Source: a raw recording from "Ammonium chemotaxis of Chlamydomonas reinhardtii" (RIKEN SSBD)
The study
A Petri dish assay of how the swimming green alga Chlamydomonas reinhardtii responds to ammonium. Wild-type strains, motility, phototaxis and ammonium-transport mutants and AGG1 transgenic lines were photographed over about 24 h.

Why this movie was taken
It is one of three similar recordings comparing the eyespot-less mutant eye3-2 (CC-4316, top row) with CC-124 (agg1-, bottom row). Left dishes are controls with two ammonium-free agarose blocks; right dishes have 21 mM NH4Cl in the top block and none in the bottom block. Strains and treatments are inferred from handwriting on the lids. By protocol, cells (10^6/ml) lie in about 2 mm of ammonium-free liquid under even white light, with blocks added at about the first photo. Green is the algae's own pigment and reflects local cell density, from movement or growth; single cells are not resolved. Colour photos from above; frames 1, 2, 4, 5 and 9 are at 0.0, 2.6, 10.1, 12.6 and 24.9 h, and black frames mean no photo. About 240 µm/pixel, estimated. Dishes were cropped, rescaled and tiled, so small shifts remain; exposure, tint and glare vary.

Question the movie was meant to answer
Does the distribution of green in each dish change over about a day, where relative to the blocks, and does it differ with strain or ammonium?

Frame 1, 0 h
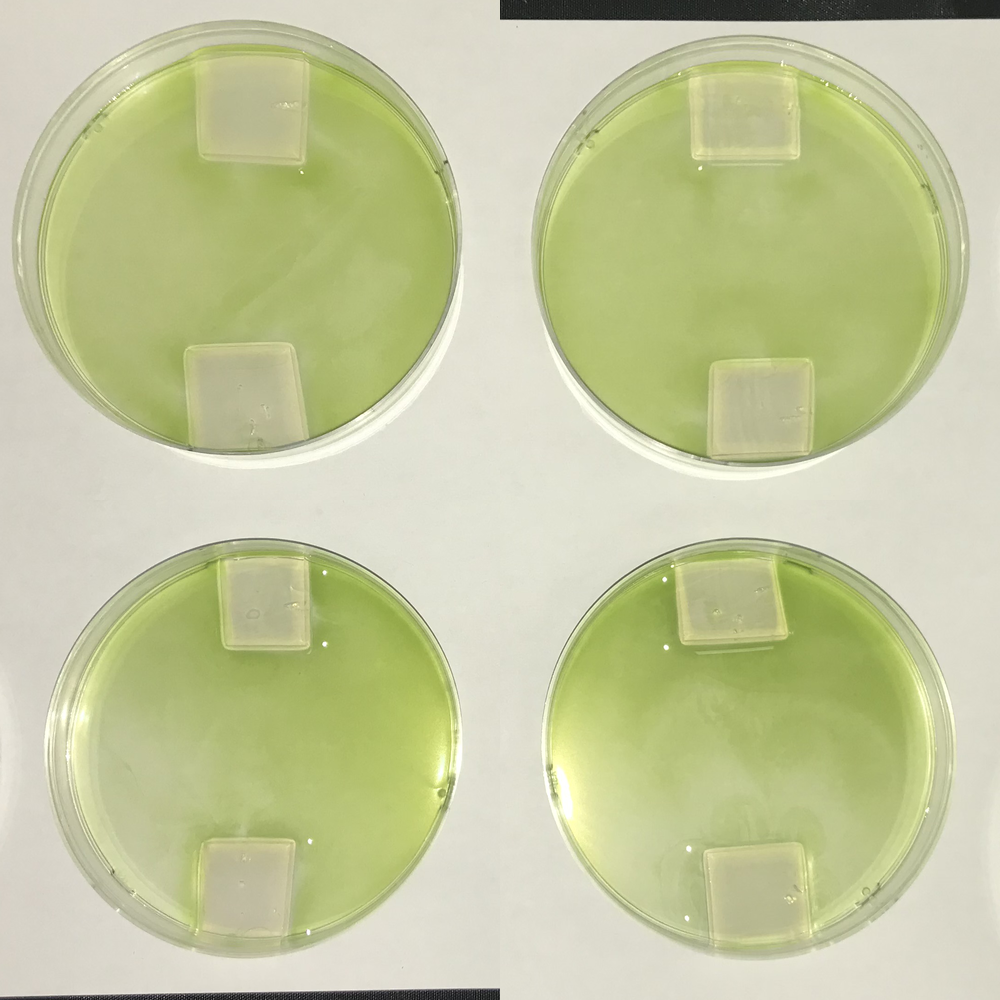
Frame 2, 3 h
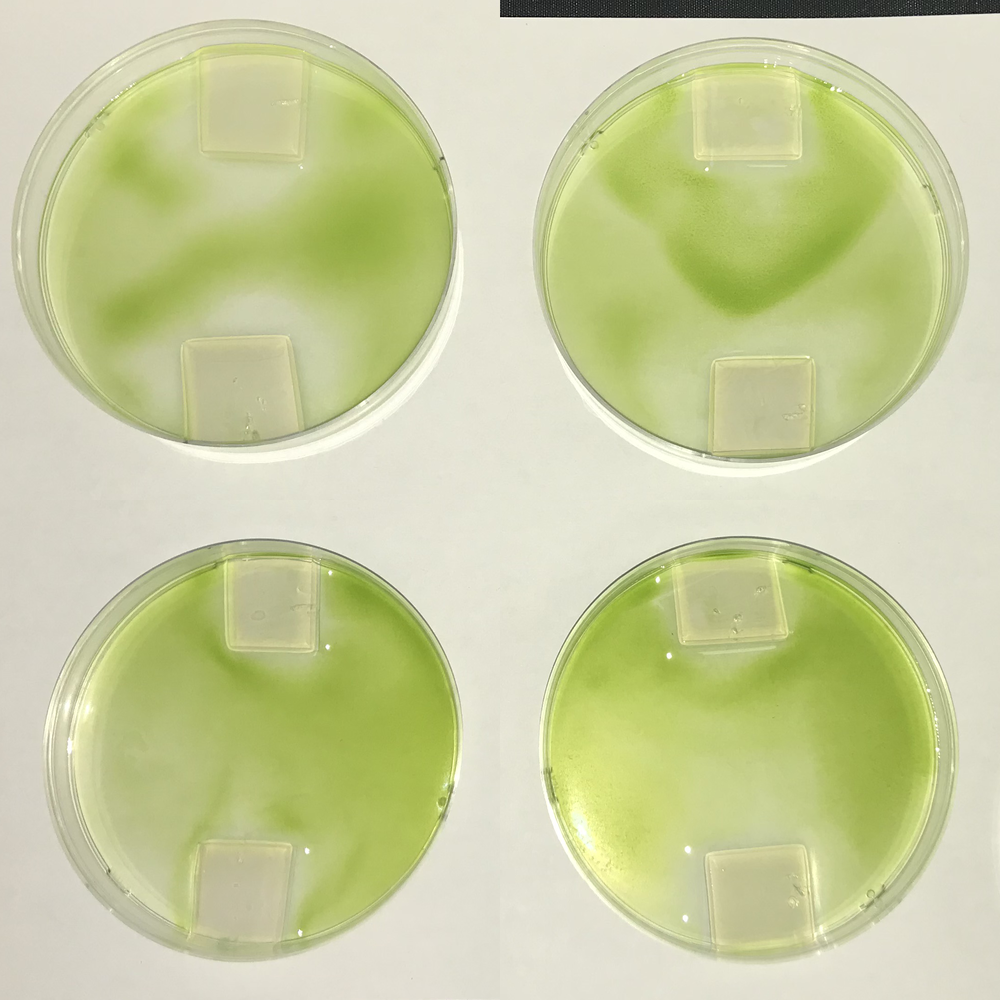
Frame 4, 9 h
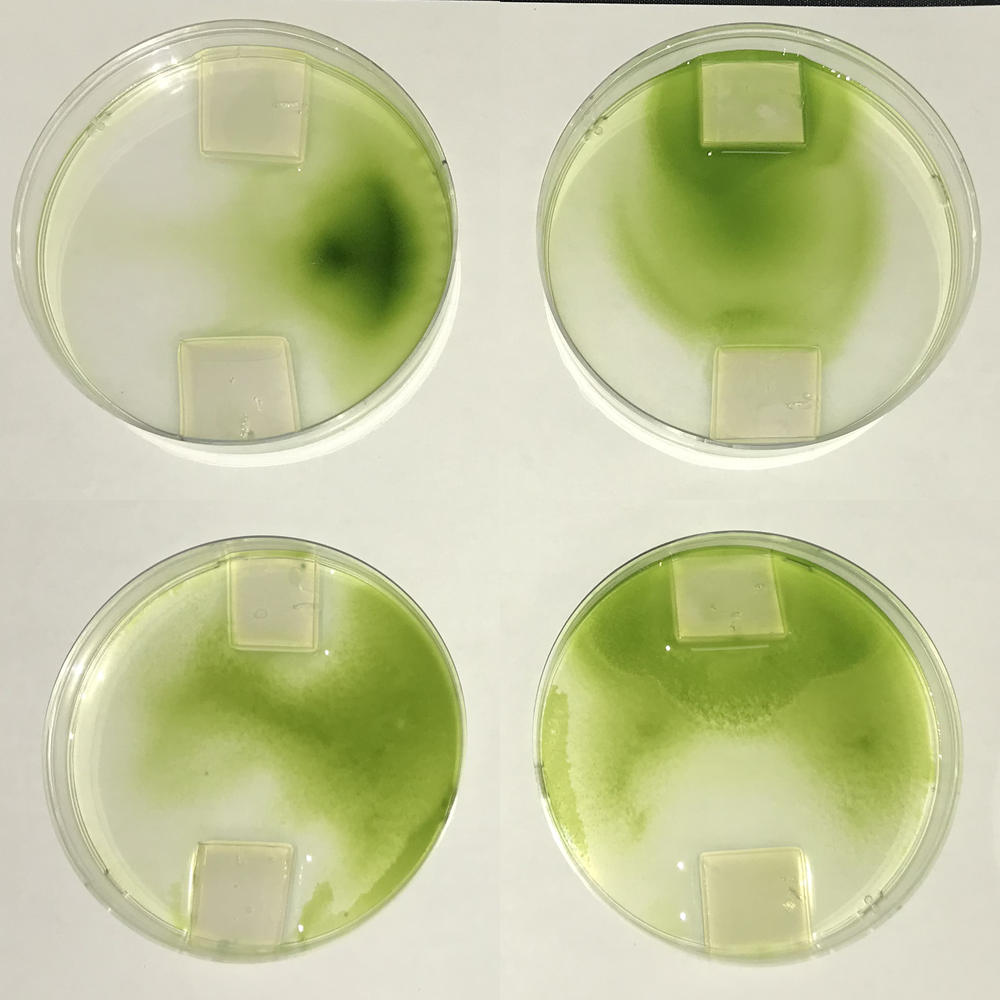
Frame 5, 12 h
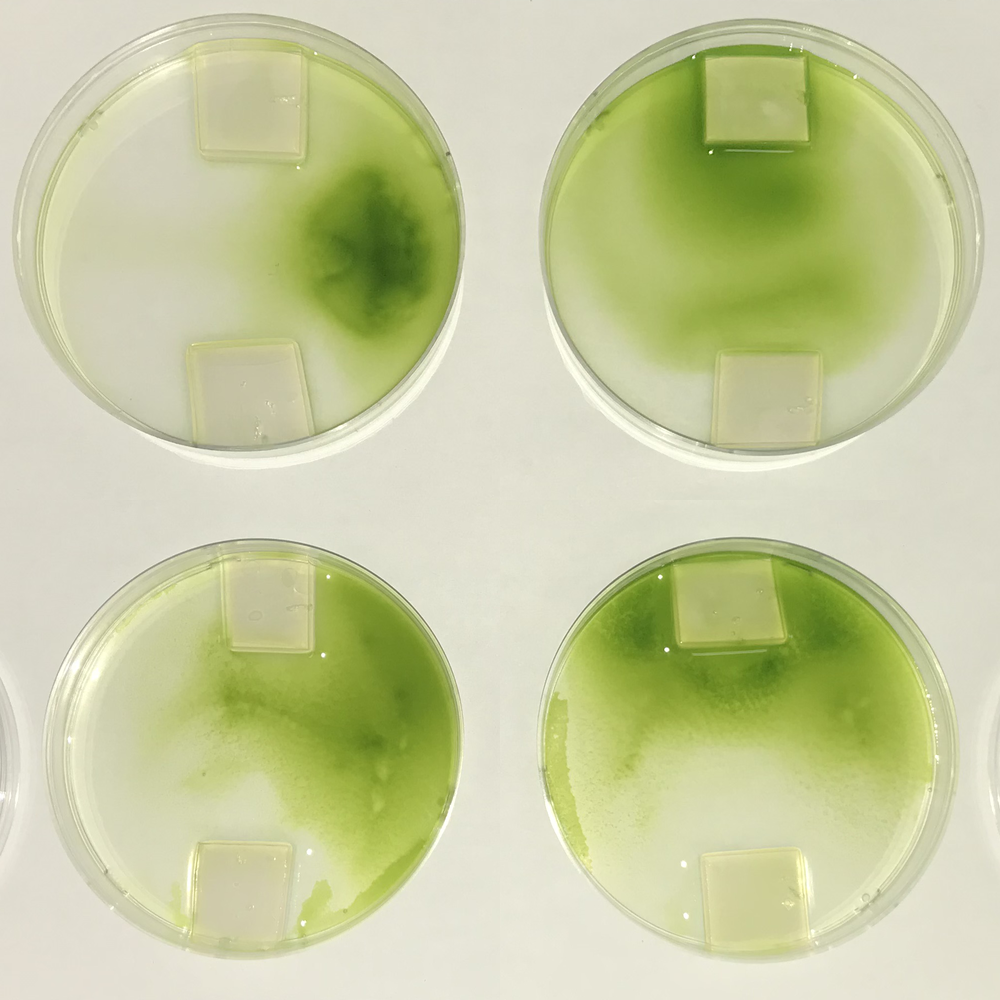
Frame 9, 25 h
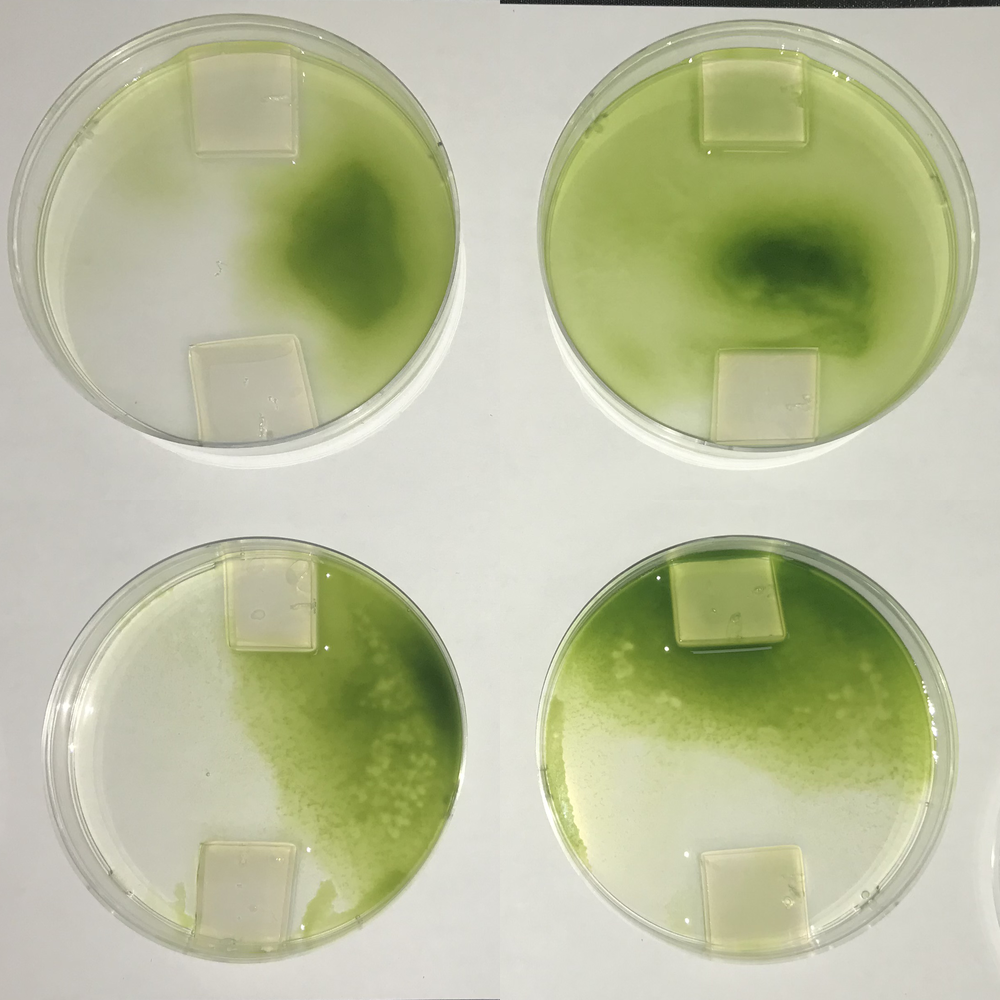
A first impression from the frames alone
Attraction is transient in eye3-2 but lasts in CC-124. Seen: both strains crowd the ammonium block at about 10 and 12.6 h. At 25 h CC-124 is densest there, whereas eye3-2 has only a moderate haze around it. The two similar recordings are noted to agree. Inference: eye3-2 may use up or flatten the gradient sooner, adapt faster or lose nitrogen-starved responsiveness. Alternatively, CC-124 cells may remain because they settled or stuck, so their persistence need not be continued chemotaxis. Strain background is confounded with the eyespot mutation.

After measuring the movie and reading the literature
Eyespot-less algae densest away from ammonium at 24h
In three of three recordings, algae without an eyespot first gathered on the ammonium side of a dish but after a day were densest near mid-dish instead, while a common laboratory strain was densest beside the ammonium block; whether the missing eyespot is the cause was not tested.

What is missing comes first. No rescued eye3-2 line, true parent, ammonium reading or motility score exists here, so the cause is untested. Relative to its own ammonium-free dish, eye3-2 loses its source bias completely in only 2 of 3 movies (0.47, 0.63; 2.02 in 8_27), and absolute source excess falls in only those two.

What is seen in 3 of 3 movies is narrower. eye3-2 first gathers on the ammonium side (source/sink greenness 2.6, 3.2, 2.2 at 5-10 h). By 23-25 h that bias is gone in the raw images (0.72, 0.50, 0.99), and the densest mass is a clump near mid-dish. CC-124 is then densest beside the source (5.8, 12.4, 5.9). Moving the rings by several pixels does not remove this contrast, nor do other ring widths or a green/red index. The dishes were cropped, rescaled and tiled from single photos; that can blur exact ratios, especially over the nearly clear CC-124 sink, but cannot make a clump. Five photos a day can hide the true peak time.

'Attraction is transient' goes further than the pixels. Ammonium-free eye3-2 dishes also clump, further right, so the late mass may show the strain's own clumping taking over. At 11-12 h the replicate source rings look ordinary against the dish mean, yet are still two to three times greener than controls on that scale: attraction was masked rather than finished. In 8_27 it may never have ended. The ammonium clump also stays denser than the control clump at 24 h, so the two are not the same thing.

'Lasts in CC-124' also needs care. Its controls drift to the top and right, and their lower halves clear as well (9-19%, against 23-51% with ammonium). Bias beyond control is present at 24 h in 3/3 (x2.4-4.8), but it fell from 7.6 to 4.8 in 8_27 and was absent at 5 h in 8_24 (0.85). Some cells look attached.

My preferred reading, at about 45%, is a weakening ammonium bias in eye3-2 overtaken by clumping, with strain background at least as likely a reason as the eyespot. The source paper says the gradient lasts 24 h and that agg1- CC-124 migrates more collectively.

The nearest paper, PMC10319813, calls eye3-2 chemotaxis normal and cites Supplementary Fig. S7, which probably plots these data but which I could not see. CC-125 peaking at about 6 h in a lane assay makes time-limited accumulation a known kind of behaviour. What is left is the late strain contrast and the clump, for these two stocks only.

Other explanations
Not exclusive of each other or of the best explanation.

1. Strain background or AGG1 rather than the eyespot (about 60% at least partly). For: CC-124 is agg1- and the paper reports AGG1 suppresses collective migration. Against AGG1 alone: AGG1+ CC-4533 reaches the source by 24 h. CC-4316's AGG1 status not found. No parent or rescue: untestable here.

2. Masking: attraction persists in eye3-2, but growth and clumping elsewhere swamp the ratio (about 35%). For: 8_27 as above; at 24 h source OD exceeds control by 0.040, 0.045, 0.122. Against: the excess fell from 0.183 and 0.082 in the other two, and those dishes are greener everywhere.

3. CC-124 stuck or settled (about 20% as main cause). For: granular lawn, pale patches, persistent rim streak. Against: lower-half OD sum falls between about 12 and 24 h in 3/3 (1385 to 1062, 1702 to 838, 1296 to 975) as the upper half rises. This is weak evidence for attraction, because ammonium-free CC-124 lower halves fall too (2770 to 2508, 2215 to 1791, 2512 to 2129; -9, -19, -15% against -23, -51, -25%). The paper argues against gliding.

4. Light or temperature bias (about 30% contribution). For: both strains' controls end on the right (centroid x about +0.5), and CC-124 controls lean to the top. Against as sole cause: CC-124 source bias exceeds control at 24 h in 3/3 (x2.4-4.8).

5. Gamete-like switch-off (about 10%). Against: CC-124, known to show it for nitrite, keeps its response.

6. Flow or bioconvection moved the clump (about 15%): untestable at 5 photos a day.

7. Cropping, glare or ring placement (<5% for the raw contrast): see a check jitter.

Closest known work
Nearest: PMC10319813 (opened): same assay, strains and almost certainly these recordings. Same: early positive eye3-2 response; CC-124 at the source at 24 h. Left as new: the late loss of raw source bias in eye3-2 and the mid-dish clump, not described in the text read (S7 not seen).

PMC11621555 (opened): lane assay, 0-24 h; CC-125 'Slope Index' peaks around 6 h. Differs: other geometry; no match for eye3; late decline not analysed in the passages read.

PMC4844308 (opened): light plus lack of nitrogen, through phototropin, switches off ammonium chemotaxis in gametes. Same: time-limited attraction. Differs: gamete differentiation; the time courses there are for nitrite.

PMC5471259 (opened): cells leave a light source and acclimate. Analogy only.

PMC7619489 and PMC3276157, both opened: eyeless mutants have altered phototaxis; no chemotaxis in the passages read.

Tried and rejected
My earlier claim that replicate eye3-2 had mostly left the source by 11-12 h: withdrawn, because relative to controls the source ring is still x2.2 and x3.1. My use of CC-124 lower-half clearing as evidence of sustained attraction: weakened, because controls clear too. The CC-124 main-movie drop from 12.4 to 5.75: not robust (17.6 to 17.1 with tighter rings; 12.4 to 18.9 with green/red colour). Dilution by growth as the sole cause: in the main movie source OD itself falls 40%, but in the replicates it does not fall consistently (0.151 to 0.124; 0.174 to 0.197). CC-124 source ratios of 1.6-1.8 at 0 h are tint, glare or uneven start, not response. ptx1 movie: not in the list. No published account of eye3-2 leaving ammonium found.

